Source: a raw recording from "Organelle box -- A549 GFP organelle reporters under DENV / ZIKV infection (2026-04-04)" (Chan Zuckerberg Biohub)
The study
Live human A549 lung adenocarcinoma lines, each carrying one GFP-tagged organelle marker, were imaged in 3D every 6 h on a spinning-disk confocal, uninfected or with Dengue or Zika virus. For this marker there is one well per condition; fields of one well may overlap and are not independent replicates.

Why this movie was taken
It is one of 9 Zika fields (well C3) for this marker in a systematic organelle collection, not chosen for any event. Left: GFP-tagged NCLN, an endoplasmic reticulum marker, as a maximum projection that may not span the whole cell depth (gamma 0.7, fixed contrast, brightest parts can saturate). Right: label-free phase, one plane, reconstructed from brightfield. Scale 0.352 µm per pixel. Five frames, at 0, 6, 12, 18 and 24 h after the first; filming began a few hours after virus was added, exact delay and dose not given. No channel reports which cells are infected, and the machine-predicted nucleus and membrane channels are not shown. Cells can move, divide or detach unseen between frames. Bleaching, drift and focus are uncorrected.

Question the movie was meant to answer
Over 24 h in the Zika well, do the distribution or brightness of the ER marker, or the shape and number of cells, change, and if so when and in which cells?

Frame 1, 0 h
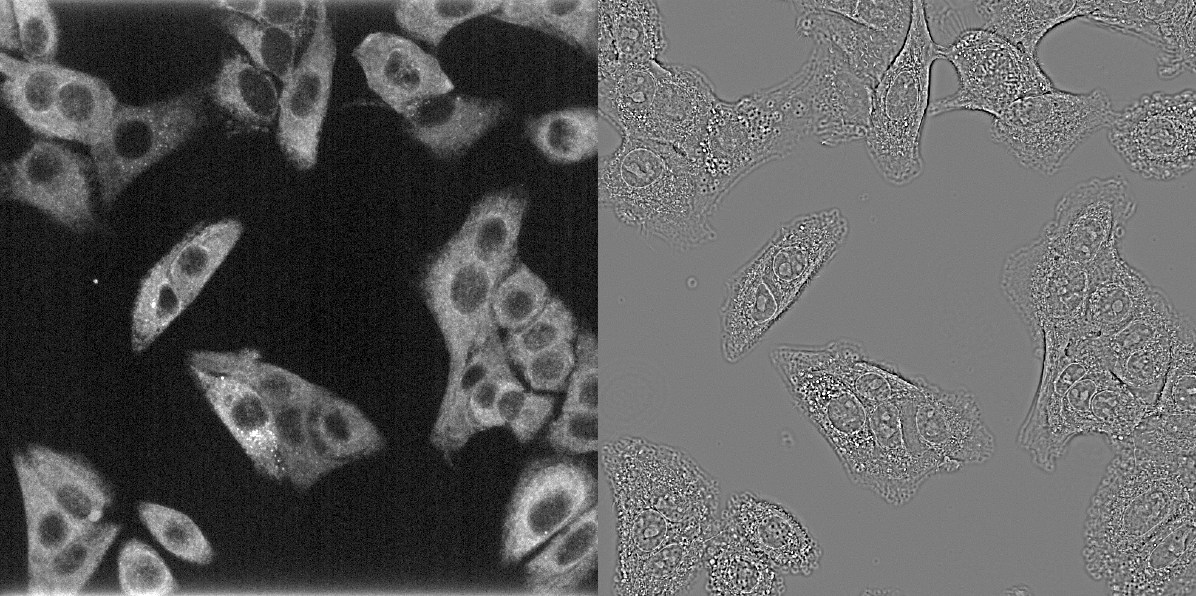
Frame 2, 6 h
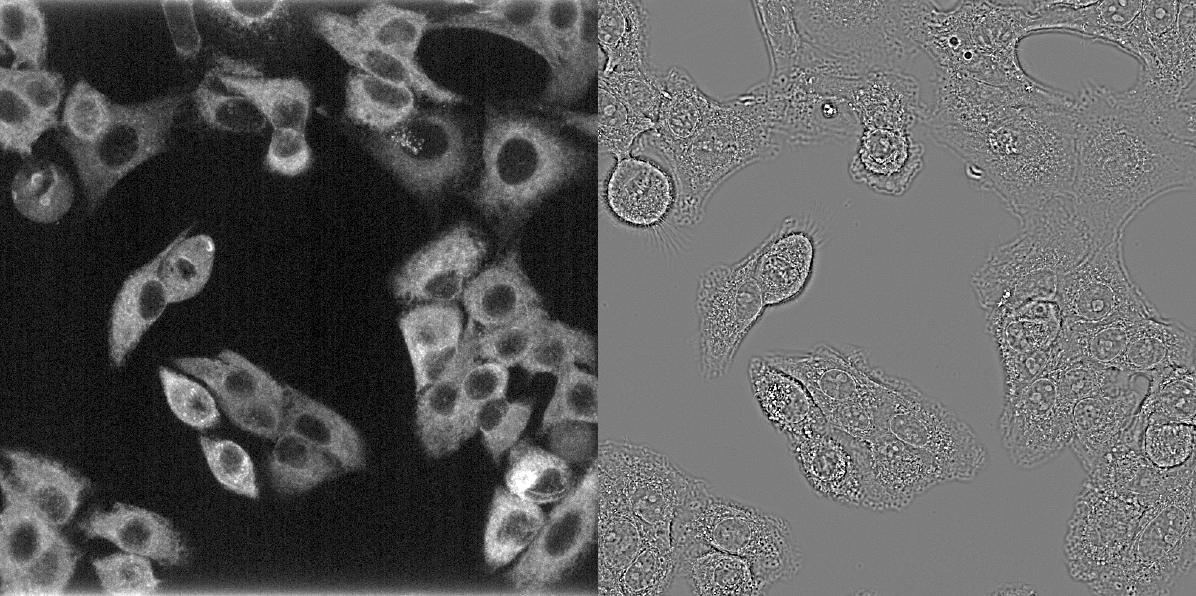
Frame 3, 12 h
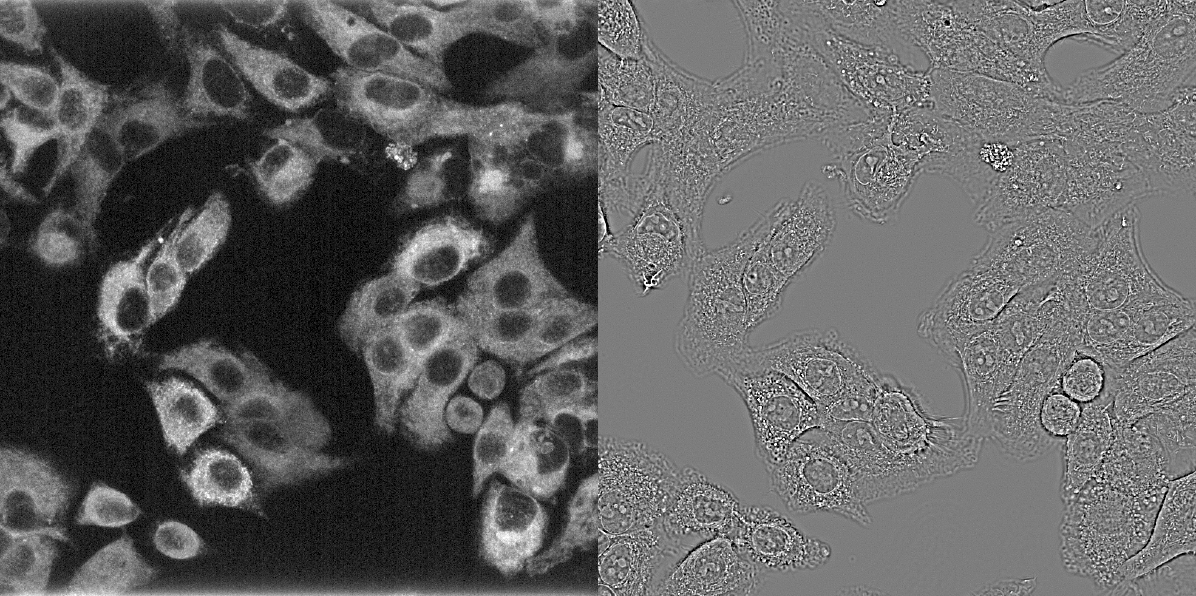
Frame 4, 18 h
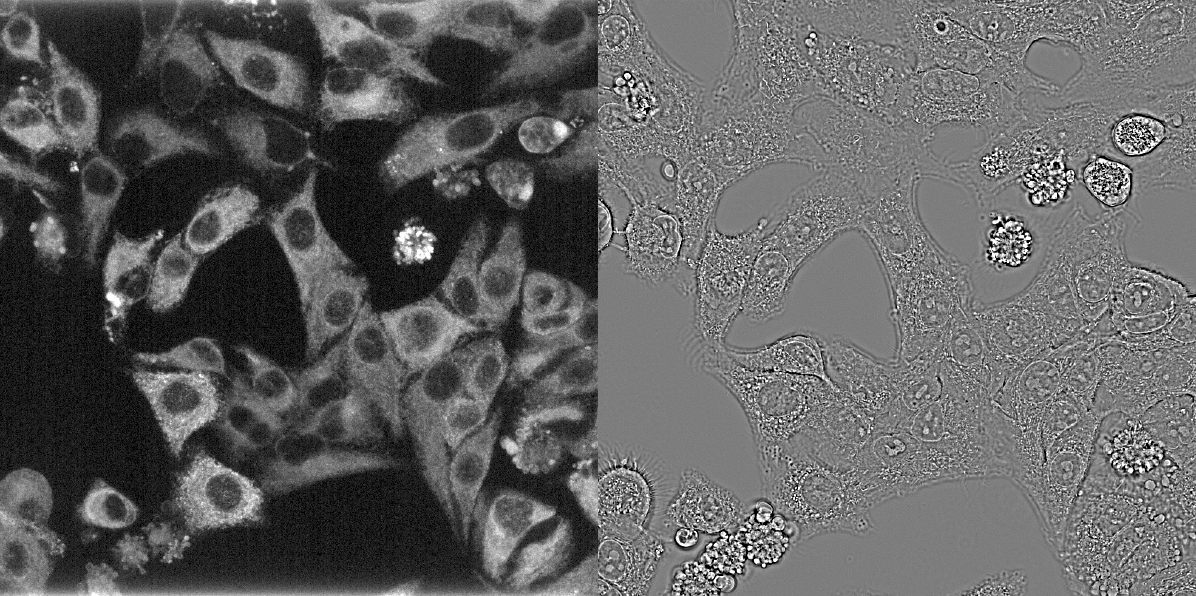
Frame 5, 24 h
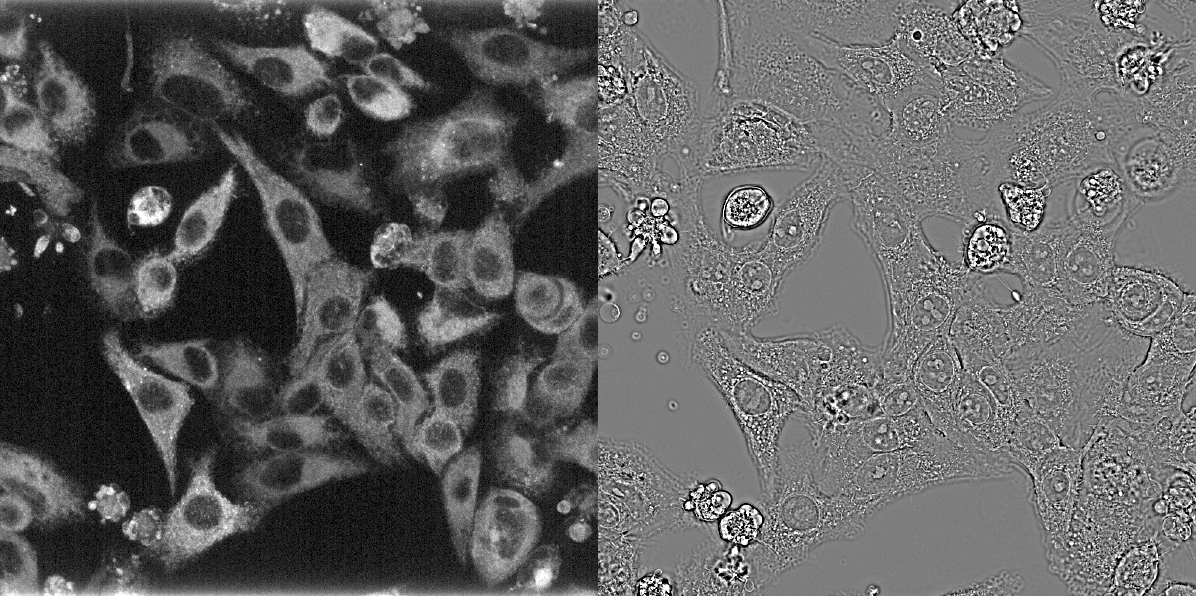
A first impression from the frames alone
NCLN-marked ER gathers into dense one-sided patches before the cells round up, carry caps and apparently die. Seen: cells with evenly filled cytoplasm at 6 h hold compact bright NCLN patches among thin strands and dark hollows at 12 h. Two rounded cells with bright NCLN caps lie there at 18 h, and granular bodies without caps at 24 h. Known: flaviviruses gather ER membrane beside the nucleus to replicate, and NCLN belongs to a complex that helps insert multi-spanning membrane proteins, which the viral polyprotein requires. Inference: the patch may be a replication compartment that takes in or retains NCLN, and collapse of the rest of the network may precede death. The 6 h gaps leave identity between frames and the order of events uncertain.

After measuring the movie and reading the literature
Zika-well cells pile ER marker beside the nucleus
In the Zika well, some still-flat cells gather an endoplasmic reticulum marker into one bright patch beside the nucleus, which looks like the known Zika replication compartment, and these patches were not followed by cell rounding or death more often than chance within 12 hours.

Tests this claim needs and cannot have here: viral dsRNA or NS3 stain, a second ER marker, z-stacks and minute-scale imaging. A test of 'patch, then death' was run and did not support it.

What is seen. At 6 h the cells in the upper right of this Zika field have fairly even cytoplasm. At 12 h two cells show a compact bright NCLN patch among dim strands and hollows. The patches are unsaturated, about twice as bright as the cytoplasm there at 6 h, or more, and the cells are flat in phase. The finding rests on two cells in this movie; two other detector hits at 12 h are ordinary perinuclear cytoplasm.

The patch repeats. One detector, limited to flat cells, finds 4, 12 and 9 at 12 h in three Zika fields, and 4, 8, 9 at 12, 18, 24 h in one Dengue field. Two uninfected fields give none in nine of ten frames and two in the tenth. Similar cell cover does not give patches in uninfected_5. But there is one well per condition, and whole-field measures move little.

What fails. The reader proposed that patches come before rounding, caps and death. Two capped round cells do lie there at 18 h, and rounded or granular area rises to 5.4%. Yet among 25 patches at 12 h, rounded or granular texture follows nearby in 10, with about 8.4 expected by chance. A flat patch remains nearby at 18 h in 18 of 25, and through 24 h in 9 of 25, about twice chance. I saw obvious single caps only in the original pair among 39 textured regions, and uninfected rounded cells also hold bright NCLN clumps. The 24 h loss of caps may be depth. Filming stops at 24 h, so later death is open.

Projection. A maximum projection can brighten thick places. Flat phase argues against this for the compact patches but does not exclude it; for caps in round cells it remains a live rival.

Explanation, inferred. The likeliest cause is the known perinuclear replication compartment (about 80%). PMC10754076 filmed Zika-infected HeLa cells whose ER network thinned and converged into perinuclear clusters holding dsRNA and viral proteins, with Dengue similar. PMC7708840 and PMC9640912 agree. Patches here measure 15-41 µm2 at our threshold, smaller than that paper's main compartments. Generic ER markers do this, so NCLN need not be specially recruited.

What is left as new is modest: in these fields NCLN, a translocon component, follows the rearrangement in A549 cells. I found no paper reporting that, and the dataset has none of its own.

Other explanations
1. NCLN selectively enriched over bulk ER because the viral polyprotein needs the multipass translocon: about 10%, as an addition to the main explanation. Untested; a generic ER marker gives the same picture.
2. General ER stress or pre-death collapse with vacuoles displacing ER, no replication compartment: about 12%. For: hollows, and phase-visible vacuoles later in ZIKV_1. Against: 18 of 25 patches still have a flat patch nearby 6 h later, and rounding or death nearby is about at chance.
3. Thickness in a maximum projection: about 5% for the compact patches, since no z-stack is available, but likely for some detector hits (2 of 4 in the main movie at 12 h are ordinary perinuclear cytoplasm) and a real concern for the 18 h caps. Uninfected rounded cells, one clearly in mitosis, also carry bright NCLN clumps (uninfected_5 at 0 and 6 h).
4. Bleaching, saturation, focus or display: about 1%. Foreground median falls about 10-26% in all movies; patches are unsaturated; GFP sharpness does not fall in virus fields.
5. Well or plating effect: about 5%; one well per condition.

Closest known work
NEAREST, opened: PMC10754076. Zika-infected HeLa with a generic ER reporter: the network becomes sparse, ER clusters grow, merge and converge beside the nucleus (50-300 µm2; dsRNA and NS proteins); 50.9% of cell ER in the compartment against 26.7% in the matching control region; live about 16-28 h after infection; Dengue also replicates in perinuclear main compartments. Same: form, place, sparse remainder, both viruses. Different: A549, NCLN, no viral stain, 6 h sampling, deaths in view. Left as new: only that NCLN-GFP follows this rearrangement, and that patches persist in flat cells at 6 h steps.
Opened: PMC7708840: fixed STED, dense crescent of central ER rich in dsRNA, ERmoxGFP and Sec61β-GFP. PMC9640912: live Dengue in U2OS, perinuclear ER signal rises over 20 h, not in mock. PMC11852961: searched only for NCLN and translocon terms, no match.
Abstracts or openings only: PMC6521869, PMC6756788 (EMC and flavivirus NS4A/NS4B); PMC7505659, PMC9630114 (multipass translocon, the first naming Nicalin); PMC7349056, PMC9431523 (Zika effects in A549).

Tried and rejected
First flatness cut-off (phase texture 22) called nearly all cells not flat; reset to 52 after viewing the texture distribution, so the cut-offs were chosen on these data. At ratio 1.8 uninfected fields give up to 8 flat hits per frame; Zika and Dengue give 10-25 from 12 h. At 2.2 uninfected flat hits are 0 in 10 of 10 frames, but main-movie counts fall to 0,0,2,1,0.
Against or weak: share of signal in the brightest 10% of flat foreground rises only from 0.198 to 0.213 in the main movie (0.189-0.216 ZIKV_1, 0.188-0.234 ZIKV_5, 0.187-0.210 DENV_1) and falls in uninfected fields (0.193-0.187; 0.197-0.180). Position linking uses a 40-pixel radius and is not cell tracking; in uninfected_6, 1 of 2 patches also links at 18 h. Rounding or death near 12 h patches is 10 of 25 against about 8.4 by chance; Dengue 0 of 4 against 0.34 per site.
Rejected: caps as Zika-specific; loss of caps at 24 h; patch as a short-term sign of death.

